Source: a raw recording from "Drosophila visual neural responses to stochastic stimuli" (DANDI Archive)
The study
The authors image neurons of the motion-detection circuit in the optic lobe of living fruit flies during visual stimulation. They alter ion channel expression in single cell types to ask how input timing relates to the speed tuning of motion detection. Mi1 is an excitatory medulla input to the direction-selective T4 cells.

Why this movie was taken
It is one of many recordings, collected to measure visual responses of identified cell types with normal or altered channels; it was not chosen for what it shows. This female fly has RNAi against the potassium channel slowpoke in Mi1. The single panel shows two-photon fluorescence (930 nm excitation) of GCaMP6f in Mi1, brighter when calcium rises. The clip runs 0 to 59.69 s, 195 frames, each averaging 4 raw frames (8689-9468 of 11577) at a stated 13 Hz (the series header's 3 Hz is taken as an error), so fast changes are blurred. What was shown on the screen during the clip is not stored. Scale is not recorded; orientation may be rotated or mirrored. Stored frames appear motion-corrected; 161 raw frames shifted by over 8 px were moved back, so black margins and jumps can appear. Stripes or uniform flicker are probably stray stimulus light. Smoothing is 1 px, contrast fixed, gamma 0.9; bleaching is not corrected.

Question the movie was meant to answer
How does calcium in Mi1 neurons with reduced slowpoke expression behave over time during a visual-stimulus session?

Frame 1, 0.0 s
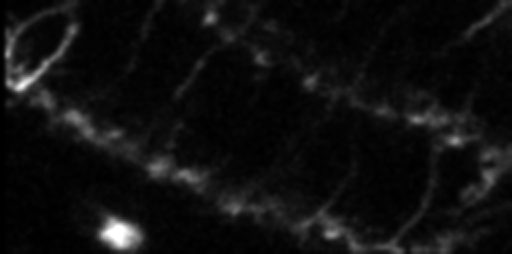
Mi1 neurons carry brightness-increment (ON) signals down through the medulla, roughly one cell per column. From other work, photoreceptor signals reach Mi1 mainly through L1, whose glutamate release inhibits Mi1 and falls when light increases. Mi1 then depolarizes, calcium enters its terminals and it releases acetylcholine onto T4 dendrites in layer M10. T4 compares inputs that arrive with different timing, so the time course of Mi1's response matters for speed tuning. Slowpoke is a calcium-activated potassium channel that helps repolarize the membrane. Its knockdown might therefore prolong or reshape calcium responses, although this recording alone, without a control, cannot show that.

Here the Mi1 arbors form two beaded bands, joined by thin neurites running across the neuropil between them. This fits the layered arbors of Mi1 in M1, M5 and M9-10, but which two layers these are is uncertain. GCaMP6f is dim in the neurites and moderate in the varicosities, varying from column to column; calcium, indicator level and focal plane could all contribute. The intense compact body outside the lower band may be a soma, and the bright loop beside that band's end is unidentified; neither brightness proves activity. With one frame, I cannot tell rest from response.

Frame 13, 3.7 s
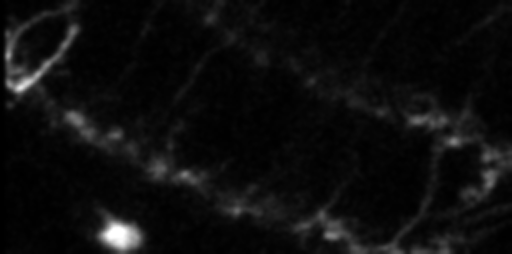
Calcium most likely falls in a subset of Mi1 arbors during these 3.7 s, with no new transient. Upper-band varicosities away from the bright cluster drop to less than half their starting signal, a neurite beyond that band to about a third and the terminal patch next to the loop to about two fifths. Much of this goes in the first 1.5 s; the sites then level off until about 3.1 s and drop again by 3.7 s. The loop and the possible soma change by less than a tenth, the bright cluster by 15 to 18%, and lower-band varicosities by up to about a quarter.

GCaMP6f normally decays within about a second, so the early drop fits channel closure and calcium clearance after earlier input, and the level stretch suggests some drive lasted a little longer. Those columns' patches of the visual field may have darkened, though the stimulus is not known. Bleaching should not spare the brightest structures. A small focal shift could add to the change, but would have to hit these scattered sites and leave the loop and possible soma alone. Nothing here reveals an effect of slowpoke knockdown.

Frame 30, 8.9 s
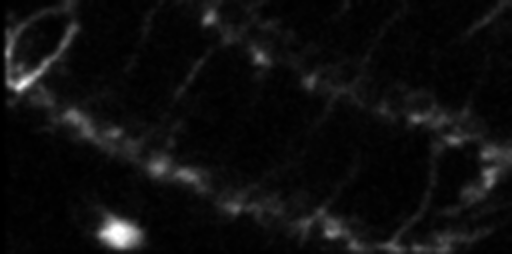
A subset of Mi1 columns probably receives a calcium rise at the end of this interval. The array stays quiet, with dim upper-band arbors, until 8.3 s; then, within one 0.3 s step, three separated upper-band varicosities jump to about two to nearly three times their quiet signal. The terminal patch beside the loop, a neurite beyond the upper band and the neurite climbing toward it gain about 60 to 80%, and lower-band terminals nearer the loop gain 20 to 50%. The bright upper cluster does not clearly join in, and the loop and possible soma stay level.

These are largely the sites that faded earlier, so that dimming was reversible and not bleaching. A rise this abrupt fits renewed depolarization: light increments in those columns' receptive fields would reduce L1 inhibition, letting calcium enter through voltage-gated channels. The stimulus is unknown, however, and a focal jump could also reveal scattered varicosities together, although steady loop and soma signals make that less likely. How long the rise lasts should help separate these. It does not yet bear on slowpoke.

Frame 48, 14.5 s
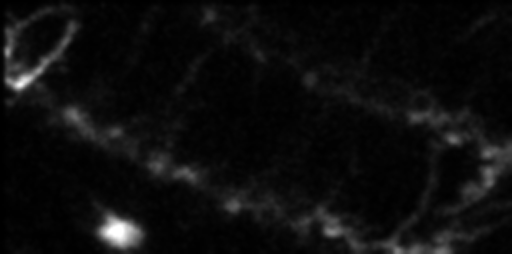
The calcium raised at 8.6 s is not a single brief transient: these Mi1 columns stay above their quiet level for about five seconds, until roughly 13.5 s. An early peak at 8.6 to 9.5 s decays over about two seconds, nearly to the quiet level by 11.7 s. A smaller second rise follows at 12.6 to 13.2 s in the upper-band varicosities, the terminal patch beside the loop and the climbing neurite, and all of them drop back together by 13.8 s. The bright cluster changes by at most about a tenth.

GCaMP6f alone would have decayed sooner, so calcium entry was probably sustained or renewed, as expected if light kept changing in these columns' receptive fields. In other work, Mi1 calcium answers a light flash with a transient and then a plateau that ends when the light goes off [PMC13211874]. Fine neurites fade and return in step with the varicosities, which fits calcium within the same cells, although slight movement through focus could add to it. Without the stimulus timing, the fading cannot be read as slow or fast repolarization caused by slowpoke knockdown.

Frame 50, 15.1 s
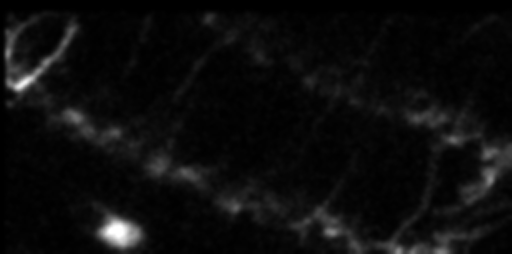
The brain most likely moved here, and this movement rather than any change in Mi1 calcium explains the altered view. Within 0.3 s, a thin neurite rising from the lower band toward the upper one becomes visible, and it is clearer at 15.1 s. The neurite near the loop sharpens into a continuous process, and faint ones appear beyond the upper band. One lower-band varicosity loses its compact shape, while the upper-layer varicosities that were active until 13.5 s keep their quiet level.

Calcium entering a Mi1 cell should brighten its existing outline; it would not readily sharpen neurites while reshaping varicosities. A black margin opens at the same time and widens from 14.8 to 15.1 s, showing that the recording was being shifted to follow a growing displacement. The bright cluster, possible soma and loop change little, giving no sign of an array-wide response. The active sites had already fallen quiet about a second before this movement, so it cannot account for their fading.

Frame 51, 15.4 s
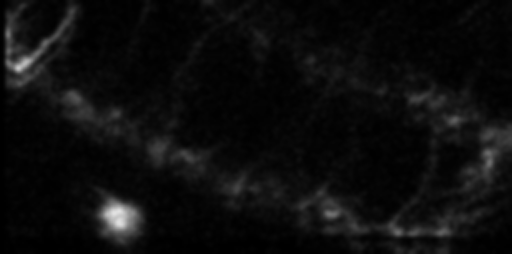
The Mi1 cells show no calcium response here; their arbors look dimmer because images aligned to two positions were averaged. Both arbor layers, the possible soma and the loop shift together by the same amount, the loop's edge doubles, lower-band varicosities spread, and the bright body broadens and loses its saturated core. Overlaying two copies of one sharp view, about a quarter at the previous position and three quarters at the new one, reproduces nearly all of this. The brain's displacement had begun by 14.8 s, but this sudden step mainly reflects how frames were realigned. Falling calcium would dim varicosities in place, so the dimming should not be read as repolarization.

The bright body keeps a tapered process pointing toward the lower band, which supports a soma with its primary neurite. In other work, Mi1 somata lie in the medulla cortex, outside layer M1. If this is one, the lower band is probably the distal, M1 side, although the process cannot be followed into it. Slowpoke's role remains untested here.

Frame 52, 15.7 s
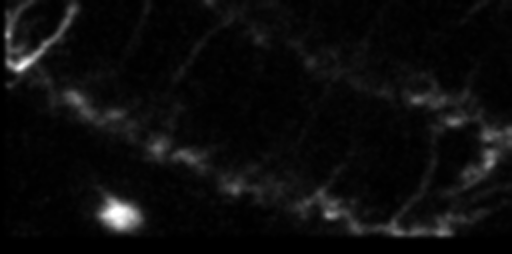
The Mi1 arbors come back into register because every averaged image now has the same alignment, not because their calcium rose. Within 0.3 s the lower-band varicosities become compact again, the possible soma regains its saturated core, the loop's doubled edge becomes single and thin neurites sharpen, all together. A visual response would brighten Mi1 varicosities in place, column by column, without sharpening a soma and the unidentified loop in step. This confirms that the dimming at 15.4 s was mostly blur from averaging different positions. The wide black margin, which widened gradually before this, shows that the brain is still displaced and has probably paused rather than returned.

The clearer view helps the anatomy: one neurite runs from the lower band to the bright upper cluster, and another leaves the lower band partway across. This fits Mi1 axons linking layers within columns. The sites that were active at 8.6 s remain at their quiet level, and slowpoke's effect remains untested.

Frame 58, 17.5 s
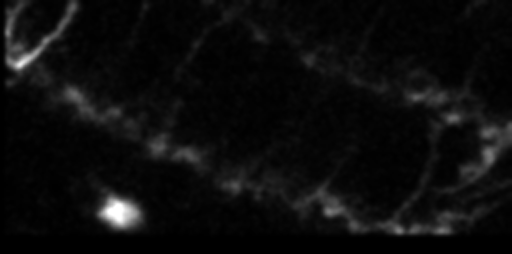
The Mi1 neurons stay near a steady calcium level for these 1.8 s, with no transient shared across the array or sustained in a single column. Their varicosities in both layers keep their places and roughly their brightness. Some lower-band ones soften slightly, and thin neurites fade in and out from frame to frame, which fits small residual focal changes better than calcium entry. The possible soma and the loop hold steady too, and the persistent black margin supports the view that the brain paused at a displaced position.

In other work, Mi1 responds to light increments with graded depolarization, and its calcium signals last a few hundred milliseconds or longer. A strong response should therefore span one or more of these frames. Its absence suggests constant light, stimulation outside these columns' receptive fields, or modulation too weak or fast to survive averaging. Slowpoke knockdown produces no obvious large, slow calcium oscillations here, but faster instability could be hidden.

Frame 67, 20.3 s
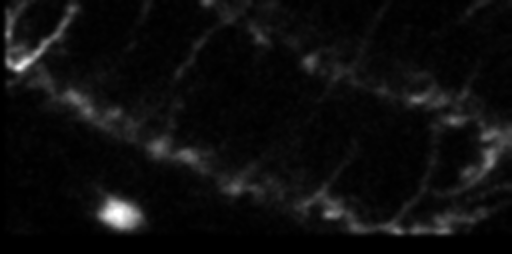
The same subset of Mi1 columns that responded at 8.6 s probably gains calcium again. Between 18.2 and 19.1 s, two upper-layer varicosities and a process beyond that layer nearly double their signal, while the neurite climbing toward the upper layer, the terminal patch beside the loop and the lower-layer terminals near it gain roughly 30 to 80%. The sites then weaken but remain above their starting level at 20.3 s, longer than a single GCaMP6f decay, so calcium entry probably continues. Other lower-layer terminals and the bright cluster change by 15% or less, and the possible soma does not brighten.

The sites recur in place, about ten seconds after the last rise, as repeated light increments in neighbouring receptive fields would produce by lifting L1 inhibition. The brain revisiting a similar depth is a weaker explanation, because it should dim some structures as it reveals others, whereas the array shows almost only gains. Small focal changes may still alter the faintest neurites. Without the stimulus timing, the slow decline cannot be credited to slowpoke knockdown.

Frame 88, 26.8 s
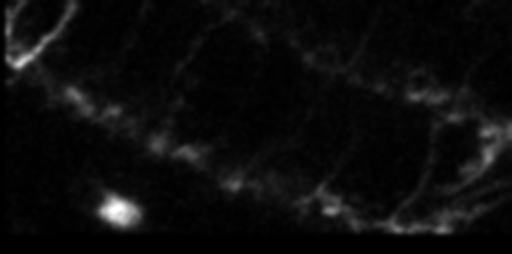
The active Mi1 columns receive one more burst of calcium before falling quiet. At 21.2 to 21.5 s the rounded varicosity midway along the upper layer rises to about 1.8 times its level a second earlier, and the terminal patch beside the loop to about 1.7 times. All the active sites then decline and reach their quiet level by about 23.7 s, where they stay to 26.8 s: the rounded varicosity is then at about a third of its peak, the climbing neurite at about three fifths. The loop and possible soma change by less than 5%, and the bright cluster by about a tenth.

The raised phase that began near 18.5 s therefore lasted about five seconds, as the one from 8.6 s did. A second burst within it suggests that drive to these columns changed partway through; the shared return to quiet fits L1 inhibition returning, channels closing and calcium being cleared. Focal drift would not hold the loop and possible soma steady while scattered terminals lose half their signal. The fade follows renewed input, so it is not evidence of delayed repolarization from slowpoke knockdown.

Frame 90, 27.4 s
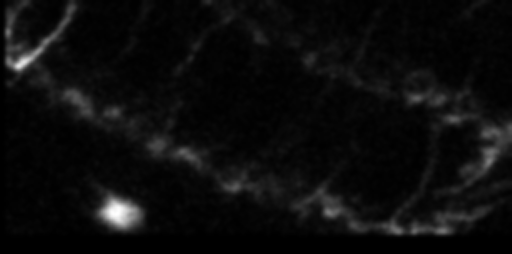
The Mi1 columns stay at their quiet calcium level, and what changes over these 0.6 s is probably a slight shift in depth. Lower-layer varicosities dim by no more than about a tenth, close to the frame-to-frame noise, while a short oblique neurite leaving that layer becomes straighter and the neurite climbing toward the upper layer gains some contrast. A fall in calcium would not do both, and the upper-layer varicosities that were active until about 23 s show no clear rise.

The ring-like profile beside the bright cluster becomes clearer, and a second, larger one appears next to the rounded varicosity at 27.1 s but is largely gone by 27.4 s. These are probably fine Mi1 processes curving around something unlabelled, such as other neurons' processes or a trachea, and crossing the plane briefly. The possible soma and the loop stay bright. None of this reveals how slowpoke knockdown affects Mi1.

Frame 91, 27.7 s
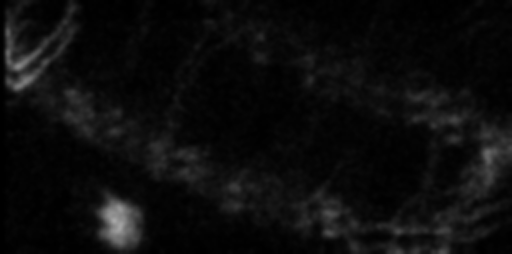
The Mi1 arbors look dimmer here because two alignments of the same view were averaged, not because calcium fell and probably not because the brain jerked. Within 0.3 s the loop becomes two parallel outlines, lower-layer varicosities split into fainter pairs, the neurite climbing to the upper layer doubles, and the possible soma stretches and loses its saturated core, all by the same distance along the same direction. Adding two copies of the previous sharp view in equal parts, one of them displaced, reproduces almost the whole pattern. A real movement would be expected to smear structures over intermediate positions as well.

The black margin is filled because one copy covers the strip that the other lost; it does not show that the brain moved back. Calcium clearance would dim each Mi1 terminal in place and leave it single. These columns were quiet just before this moment, so there was no raised signal to lose. A small calcium change could still be hidden, so slowpoke's effect cannot be judged here.

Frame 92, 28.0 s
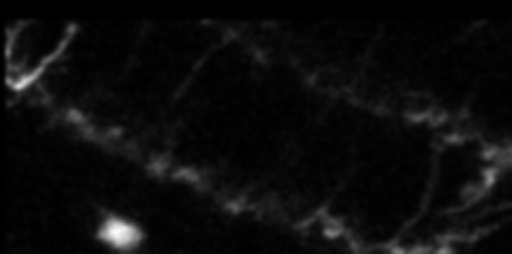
The Mi1 arbors regain their sharp form because all the averaged images share one alignment again, with no sign that their calcium rose. Within 0.3 s the loop's two outlines merge into one, paired lower-layer varicosities become single compact swellings, and the possible soma recovers its saturated core. The neurite climbing toward the upper layer is again one thin process. A visual response would brighten Mi1 varicosities column by column, and would not sharpen all of these together. The earlier dimming was therefore signal spread between two positions, not calcium clearance.

The black margin has reopened on the opposite edge, and the arbors sit where they did before 15.4 s, but nearly the same strip of tissue is visible as at 27.4 s. The brain itself therefore probably kept the displacement it reached near 15.7 s. Continuous neurites, including one joining the lower layer to the bright upper cluster, show the Mi1 axons spanning the layers intact. The previously active sites are still at their quiet level, and slowpoke's effect is untested.

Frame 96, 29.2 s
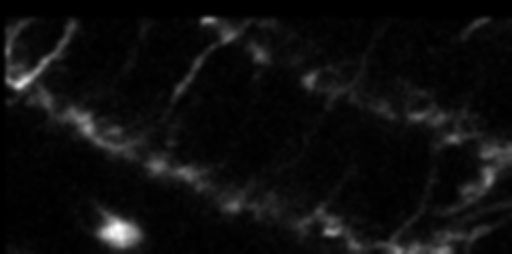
A subset of Mi1 cells is very probably gaining calcium. From 28.6 to 29.2 s, the neurite climbing toward the upper layer more than doubles in signal along the path it already had. The upper-layer varicosities around its end, the rounded one midway along that layer and a process beyond it brighten about two-fold or more, as do the lower-layer terminals near the loop and a curved process among them. The bright cluster gains little, and the loop and possible soma stay within about 2%, so the rise is far from uniform across the array.

Similar sites brightened near 8.6 and 18.5 s, making this the third onset, each close to ten seconds after the last. Repeated ON input, relieving L1 inhibition and opening calcium channels, would explain that. The curved lower-layer process rises by the same factor and at the same time as its neighbours, so its own calcium probably increased rather than its focus. A slow brain movement recurring at this spacing is less likely, since no structures fade as these brighten. Slowpoke's role remains untested.

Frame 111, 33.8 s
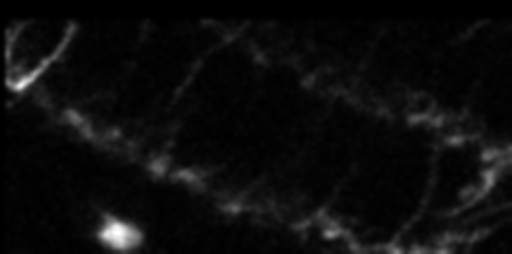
The third calcium rise has a brief peak and a longer, lower phase behind it. The Mi1 sites that brightened at 29.2 s lose much of that extra signal within about a second: the climbing neurite fades along an unchanged path, and the upper-layer endings near it and the curved lower-layer process drop by 30.2 s. The drop is fast enough for channel closure and calcium clearance, with GCaMP6f following. Most sites nevertheless stay above their quiet level until about 33.5 s, and only then return to it.

At 30.8 s the rounded upper-layer varicosity and the terminal patch beside the loop rise again together before fading, so these columns probably received a second input within the same five-second phase. A thin neurite crossing from the lower layer to the upper one and beyond strengthens at that time too. It gives the clearest view yet of a probable Mi1 axon linking the layers, and its calcium may rise with its ending. The loop and possible soma stay within about 5%. The decay mixes new input with clearance, so these time courses cannot measure slowpoke's effect.

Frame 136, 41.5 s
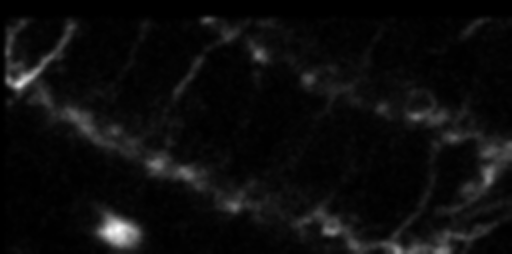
The same subset of Mi1 cells probably gains calcium again, a fourth rise about ten seconds after the last. The array is quiet to about 36 s; the climbing neurite and the terminals beside the loop strengthen slightly by 37.5 s, then the whole subset steps up between 38.5 and 39.1 s, along existing paths. The upper-layer varicosities and the process beyond that layer gain about 60%, and the climbing neurite and the terminals beside the loop about double. The bright cluster, possible soma and loop stay nearly steady. This regular recurrence favours a repeating stimulus that relieves L1 inhibition in these columns.

The signal does not simply decay after its onset. Several sites peak at 40.6 s, dip together at 41.2 s and rise again by 41.5 s, when the compact varicosity near the climbing neurite's end reaches its highest level of this phase while the terminals beside the loop recover only partly. Columns therefore seem to receive changing input of differing strength within one raised phase. A ring-like upper-layer profile sharpens too, so focus may contribute a little. The prolonged signal cannot be assigned to slowpoke knockdown.

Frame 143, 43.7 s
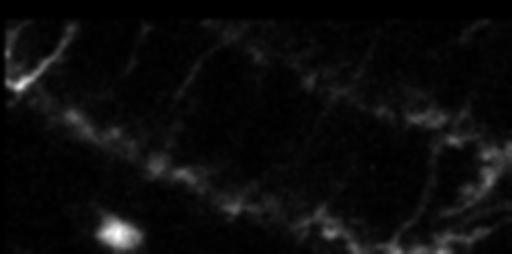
The Mi1 cells that gained signal by 39.1 s are relaxing, so this fourth raised phase lasted about five seconds. The compact upper-layer varicosity near the climbing neurite's end loses most of its extra signal by 42.2 s. The rounded one midway along that layer is still bright at 41.8 s and then fades, while the climbing neurite dims more gradually. The terminal patch beside the loop gains once more around 42 s and then drops by 43.1 s. By 43.7 s the whole subset is back at its quiet level, and the bright cluster, possible soma and loop have changed little.

Channel closure and calcium clearance as ON drive ends would dim terminals in place, and columns receiving their last input at different moments could explain the staggering. A neurite spanning the layers strengthens up to 42.2 s and then weakens with the varicosities, which fits calcium falling along a Mi1 axon, although focus could add to it. The slower decline of some sites therefore cannot be read as delayed repolarization from slowpoke knockdown.

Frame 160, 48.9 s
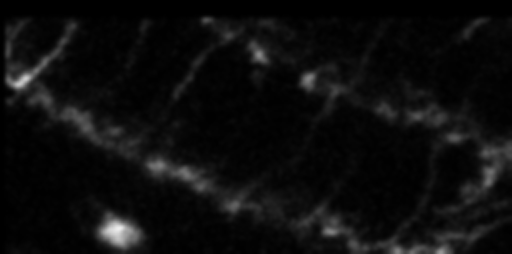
A fifth calcium rise has begun in the same subset of Mi1 cells, again about ten seconds after the last. These cells stay dim from 44.6 to 48.3 s, then within 0.6 s the climbing neurite, two compact upper-layer varicosities, the process beyond that layer and the terminals beside the loop brighten, the varicosities to nearly three times their quiet signal. Lower-layer terminals nearer the loop gain roughly 40 to 50%, while the bright cluster gains about a tenth or less and the possible soma and loop stay nearly level.

This constant spacing, with rises much faster than the quiet gaps, fits a repeating light increment that lifts L1 inhibition and lets calcium enter Mi1. A neurite spanning both layers, faint along the same path at 43.7 and 47.1 s, doubles in strength; this is probably a Mi1 axon whose calcium rises together with its upper-layer ending. A ring-like profile beside the rounded varicosity brightens in step with it, so it may be part of the same ending. Movement locked to the stimulus would share the rhythm, but should dim some structures too. The weakly responding cluster may belong to columns outside the stimulated area. The recurrence says nothing specific about slowpoke.

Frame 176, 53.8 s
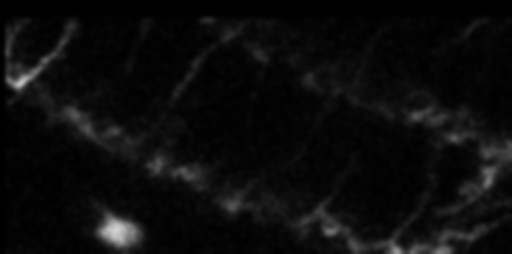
The fifth calcium rise in this Mi1 subset runs its course, with a sharp early peak and then a lower phase that persists to about 53.5 s. The rounded upper-layer varicosity peaks at 49.2 s and loses most of its extra signal by 50.5 s; the compact one near the climbing neurite's end peaks slightly earlier and is already declining by 49.8 s. The neurite spanning the layers is also strongest at 49.2 s and dims along the same path as its upper ending, supporting one Mi1 axon whose calcium falls throughout.

The early drop fits channel closure or adaptation, with GCaMP6f following. Many sites then hold at about 1.3 to 2 times their quiet level, with small renewed rises near 51.1 and 53.2 s, before the step down by 53.8 s. Residual calcium alone would not rise again, so weaker input probably continued for the whole five seconds. The bright cluster and possible soma hold nearly steady. The upper-layer varicosities dimmed sooner than in the fourth phase, which argues against a fixed slow decay imposed by slowpoke knockdown.

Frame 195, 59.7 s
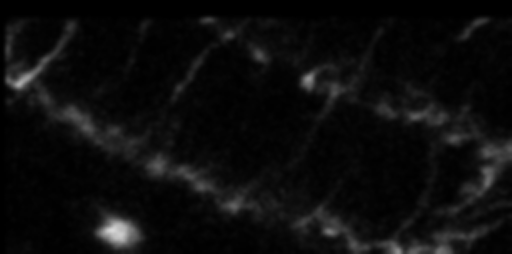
The same Mi1 subset very probably gains calcium a sixth time, again about ten seconds after the last rise. Its upper-layer varicosities stay dim through 57.8 s. By 58.8 s the rounded one and the compact one near the climbing neurite's end are about three times brighter in place, and the neurite spanning the layers, the climbing neurite and a process beyond the upper layer reach two or more times their quiet signal by 59.4 s. Lower-layer terminals nearer the loop gain more modestly, while the possible soma does not and the bright cluster barely does. This fits periodic ON drive lifting L1 inhibition, with calcium rising along the axon as well as in its endings.

The ring-like profile is already faintly visible at 56.6 to 57.8 s and then brightens with the rounded varicosity, as it did at 48.9 s, so it probably belongs to the same ending. By 59.7 s the compact varicosity is declining while the rounded one and the axon stay bright, but the clip ends before they decay. Without stimulus timing or a control, slowpoke's effect remains untested.

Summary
Mi1 neurons carry ON signals through the medulla to T4. From other work, light increments reduce L1's inhibition of Mi1, which depolarizes, admits calcium and releases acetylcholine. Here, one subset of Mi1 arbors gained calcium every ten seconds, with onsets near 8.6, 18.5, 28.6, 38.8, 48.6 and 58.5 s. Each raised phase lasted about five seconds and was followed by about five quiet ones; the fading from 0 to 3.7 s was probably the end of an earlier phase. Within a phase the signal stepped up in under a second, usually peaked early, then stayed partly raised with smaller renewed rises before returning to quiet. In other work, Mi1 calcium answers a light flash with a transient, then a plateau that ends with the light [PMC13211874].

Focal drift does not explain the rhythm: about two fifths of the arbor area brightened in every complete phase and none consistently dimmed. The bright upper cluster joined only weakly, by about a tenth or less; the possible soma did not. Soma, loop and cluster lost a quarter to a third of their signal over the minute, probably mostly bleaching. The brain was displaced near 15 s and stayed so; the blur at 15.4 and 27.7 s came from averaging two alignments of the same view.

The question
Largely. In this fly, Mi1 calcium alternates between about five seconds raised and five quiet in some arbors, with responsive varicosities reaching two to nearly four times their quiet level, and no strong array-wide transient. The best evidence is the quiet state at 33.8 and 57.8 s against the rises at 39.1, 48.9 and 58.8 s; 59.7 s still shows the bright rounded varicosity and axon. The same ten-second period is clear in three other flies of the dataset, two with extra slowpoke and one with the knockdown, and weak in another knockdown fly. A shared stimulus cycle therefore probably sets the rhythm, not the loss of slowpoke. The stimulus itself is not stored, frame averaging blurs kinetics, and these flies differ in imaging plane and response strength, so the movie does not say what the knockdown changes.

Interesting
First, only some Mi1 arbors respond strongly. The weakly responding cluster could view unstimulated space, be unhealthy, or carry so much indicator that changes are hard to see. The difference is fairly sure, its cause is not. Mapping receptive fields and then presenting full-field flashes would test this.

Second, a neurite spanning both layers brightens with its upper-layer ending at 48.9 and 58.8 s, by about two-fold. Calcium may enter along the Mi1 axon as well as at terminals, although focus could contribute. Confidence is moderate. Fast volumetric imaging with a calcium-insensitive red marker would separate these.

Third, sites peak at different moments within a phase and their order varies: the rounded varicosity peaked near 21.2 s, well after the 18.5 s onset, and the compact one near the climbing neurite's end peaked again at 41.5 s, but both peaked within a second of the 48.6 s onset. Local input timing is the likeliest cause; confidence is moderate to low. Repeated identical flashes, imaged faster with and without slowpoke RNAi, would test whether decay belongs to the ending, the stimulus or the channel.

